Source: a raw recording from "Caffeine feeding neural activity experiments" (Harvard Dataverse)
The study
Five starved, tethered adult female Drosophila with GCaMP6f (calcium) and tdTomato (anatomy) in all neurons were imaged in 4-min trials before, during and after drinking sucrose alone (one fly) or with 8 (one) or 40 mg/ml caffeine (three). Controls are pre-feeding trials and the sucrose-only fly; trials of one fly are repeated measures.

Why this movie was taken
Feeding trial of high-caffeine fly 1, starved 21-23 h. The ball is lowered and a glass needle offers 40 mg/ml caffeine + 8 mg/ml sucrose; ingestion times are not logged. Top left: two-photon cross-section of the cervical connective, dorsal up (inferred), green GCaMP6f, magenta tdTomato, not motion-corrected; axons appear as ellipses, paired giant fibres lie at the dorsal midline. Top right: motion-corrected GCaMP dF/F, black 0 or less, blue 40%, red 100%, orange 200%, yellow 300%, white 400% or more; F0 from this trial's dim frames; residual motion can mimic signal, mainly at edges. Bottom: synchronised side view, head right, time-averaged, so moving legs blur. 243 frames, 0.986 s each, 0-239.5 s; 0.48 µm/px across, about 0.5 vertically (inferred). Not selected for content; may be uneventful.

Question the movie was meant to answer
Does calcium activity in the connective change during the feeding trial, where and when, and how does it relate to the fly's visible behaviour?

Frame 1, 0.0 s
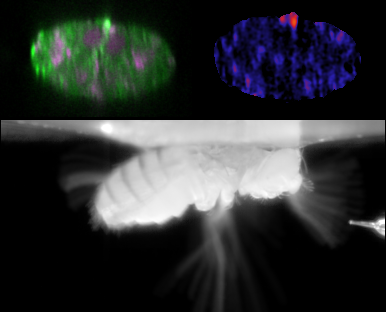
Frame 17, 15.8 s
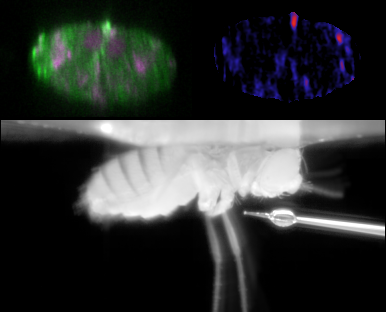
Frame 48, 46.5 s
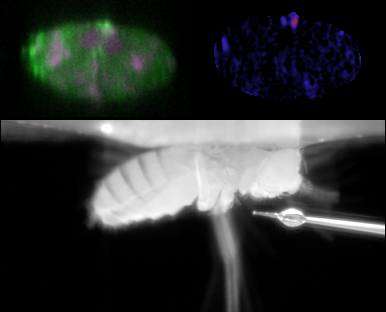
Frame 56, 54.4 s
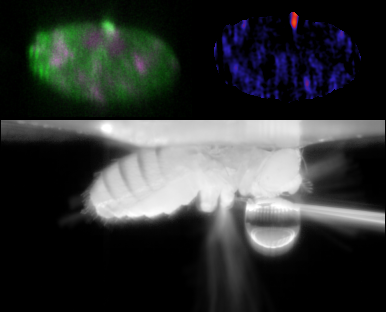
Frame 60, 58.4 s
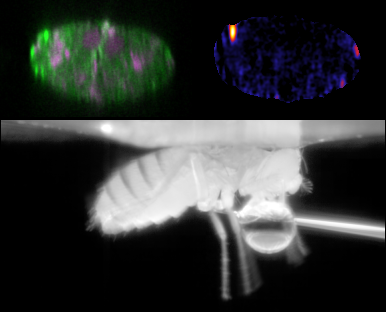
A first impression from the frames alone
The flanking pair and two lateral-edge spots behave as one bilateral ensemble that fires in only some pauses. At 5.9 s two dorsal-midline spots (up to 400% dF/F) and a spot near each lateral edge light together while the rest of the connective is near zero and the central midline axon is almost silent. The grouping recurs at about 23, 43.5 and 60-62 s, although the 60-62 s membership is slightly different. The spots are tens of micrometres apart on both sides. Their synchrony in still, sharp frames, with raw GCaMP rising far more than tdTomato, argues for a shared circuit rather than motion. The flare is conditional: at 48.5 s the legs are equally still and the ensemble is silent, and later long pauses recruit almost nothing. My inference is a bilateral command for stopping to feed, or ascending feedback from a proboscis attempt, gated by hunger or expectation. Ascending neurons that report proboscis extension are known from other work [PMC10076225]; identity and direction here are unknown.

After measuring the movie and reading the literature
Four neck axons sometimes flash together in one fly
In one tethered hungry fly, two nerve fibres at the top of the neck and one at each side lit up in the same second in three strong bursts, two of them around a brief push-out of the mouthparts, and the same four positions rose and fell together again half an hour after its caffeine feeding trial began; why is not known.

What fails or cannot be tested comes first. The grouping is not permanent: in frames 67-243 most pairwise correlations fall to 0.07-0.31, and flankR follows the central axon instead (0.77). It is not shown in any other fly (0 of 4). Axon identity, direction, coupling, hunger gating and any caffeine effect are untested; no pre-feeding trial of this fly was available.

What is seen: in the first 55 s, two axons flanking the dorsal midline and one near each side brighten in the same 1-s frames in three strong flares (about 6, 23 and 44 s), with a fourth marginal one at 39 s (r 0.65-0.90). GCaMP rises several times more than tdTomato, but tdTomato is not flat (+9 to +89%). Averaging hides lags below 1 s and can mix the flanking pair with the central axon, yet cannot join spots about 29 um apart; the right spot sits on the mask edge and is the least secure.

The reader's event at 60-62 s is different. The left spot there is another axon, 10 px nearer the midline, starting about 3 s before the dorsal pair and uncorrelated with flankL (r=0.02).

Pausing is not the key: 4 of 15 early still frames and 0 of 44 later ones carry a strong flare, and the flare at 23-24 s occurs with moving legs. Enlarged side views add a point that was not listed: the labellum drops at frames 8, 36, 40 and 45. Two of three strong flares contain such an extension, but only two of four extensions carry a strong flare, and the first flare begins 2-3 s early. My first test (p=0.003) left out those early frames; with them p is about 0.03, from unblinded labels. Foreleg posture and needle approach remain open.

The best support is a second trial of the same fly, 32 min after feeding began. A seed on one dorsal axon returns the other three positions (r 0.75-0.80) and excludes the 60-s axon. No side-camera correlate was found there, which argues against a simple movement readout, although small mouth movements might be missed. High-caffeine fly 3 has a looser bilateral dorsal group, active in 8 of its 36 stillest frames and 8 moving ones.

The passages read of the source describe whole-connective activity and late waves, not this. The nearest opened paper, Chen 2023, already has proboscis- and rest-related ascending neurons; halting neurons for feeding are also known. What is left as new is modest: conditional co-activity of four unidentified axon positions in one fly, over two trials.

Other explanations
These are not all mutually exclusive, so the figures do not sum to 100.
(a) Residual motion, registration warp or mask edge makes part of the pattern: about 10% for the set, more for RL. For: red rises 9-89%, RL at the mask edge, soft frames at 24-25. Against: green rises 5-12 times more than red at flankL, flankR, LL, RL in frames 7 and 45; raw shift correlates 0.38/-0.29 with flankL and is nearly constant in frames 5-8; same positions in a second trial. In that trial the margin at LL is smaller (green 1.46x, red 1.15x).
(b) The set includes the 60-62 s left spot, as the reader said: about 5%. Against: LM replaces LL, leads, r=0.02. A separate axon responding around drop arrival (frames 55-60) is likelier; one event only.
(c) Pure stop signal: about 10%. Against: 4 of 15 early still frames and 0 of 44 later ones carry a strong flare; firing with moving legs.
(d) Proboscis-extension ascending neurons: about 15%. For: 2 of 3 strong flares. Against: early onset, weak or no response at 2 of 4 extensions; published PE-ANs ramp over trains.
(e) Needle approach: about 10%. For: needle moves at frames 7-10. Against: onset at 4-5, needle stationary at 45.
(f) Foreleg posture: about 15%. For: forelegs held forward at 5-8 and 40. Against: moving at 24-25. Not separable with so few events.
(g) Arousal or hunger state: plausible, no test available.

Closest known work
Nearest: PMC10076225 (Chen 2023), passages opened. Same: axons imaged in the connective, some tied to proboscis extension or rest. Differs: identified lines; PE-ANs integrate trains over tens of seconds, plateau by the seventh extension, and are thought to filter out sparse ones. Left as new: only the co-activity of these four positions in one fly, without identity.
PMC9605690 (Aymanns 2022), passages opened: population imaging of descending axons; few encode rest, in inconsistent places; dorsal ones encode walking; paired ventral ones encode grooming. No feeding group in passages read.
PMC11446846 (halting circuits, Nature 2024), passages opened: Foxglove and Bluebell halting neurons for feeding, Foxglove stronger in starved flies, separate from the proboscis-extension pathway. Same theme of context-gated halting; no pan-neuronal connective imaging in passages read.
PMC9411199, passages opened: source.
PMC6197219 and PMC12222017: seen in search only, not opened.

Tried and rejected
Rejected: one fixed ensemble including 60-62 s. Rejected: pauses as necessary or sufficient. Motion as the main cause: judged unlikely, not excluded for RL. Proboscis-brightness ROI: contaminated by forelegs and by the drop after about frame 50, so extensions were called by eye in frames 1-54 only. Side-view correlates in the 32-min trial: none; the same map in the main movie does show legs, mouth and abdomen, but slow posture change is mixed in, so it is a weak positive control.

My own weak points: the still-frame test excluded frames 5-7, corrected here from p=0.003 to about 0.03; the 36 events in the later trial are flankL peaks of at least 60%, not counted four-axon events, and their 3.9 s median interval is shaped by the 3-frame minimum spacing used to find them; the seed map subtracts each frame's median, though the plain traces also give r=0.73-0.88.

Could processing produce it? One-second averaging of 16 scans can make lags below 1 s look synchronous, and 3x3 binning and smoothing can mix the flanking spots with the central axon 5-8 px away. Neither joins spots about 60 px (29 um) apart. The dF/F display is clipped at 0 and 400%, which affects correlation values and hides true peaks. Optic-flow warping and the mask edge could affect RL.

No further tool call was available for the following: counting four-axon events in the later trial, tdTomato in fly 3, blinded extension scoring.

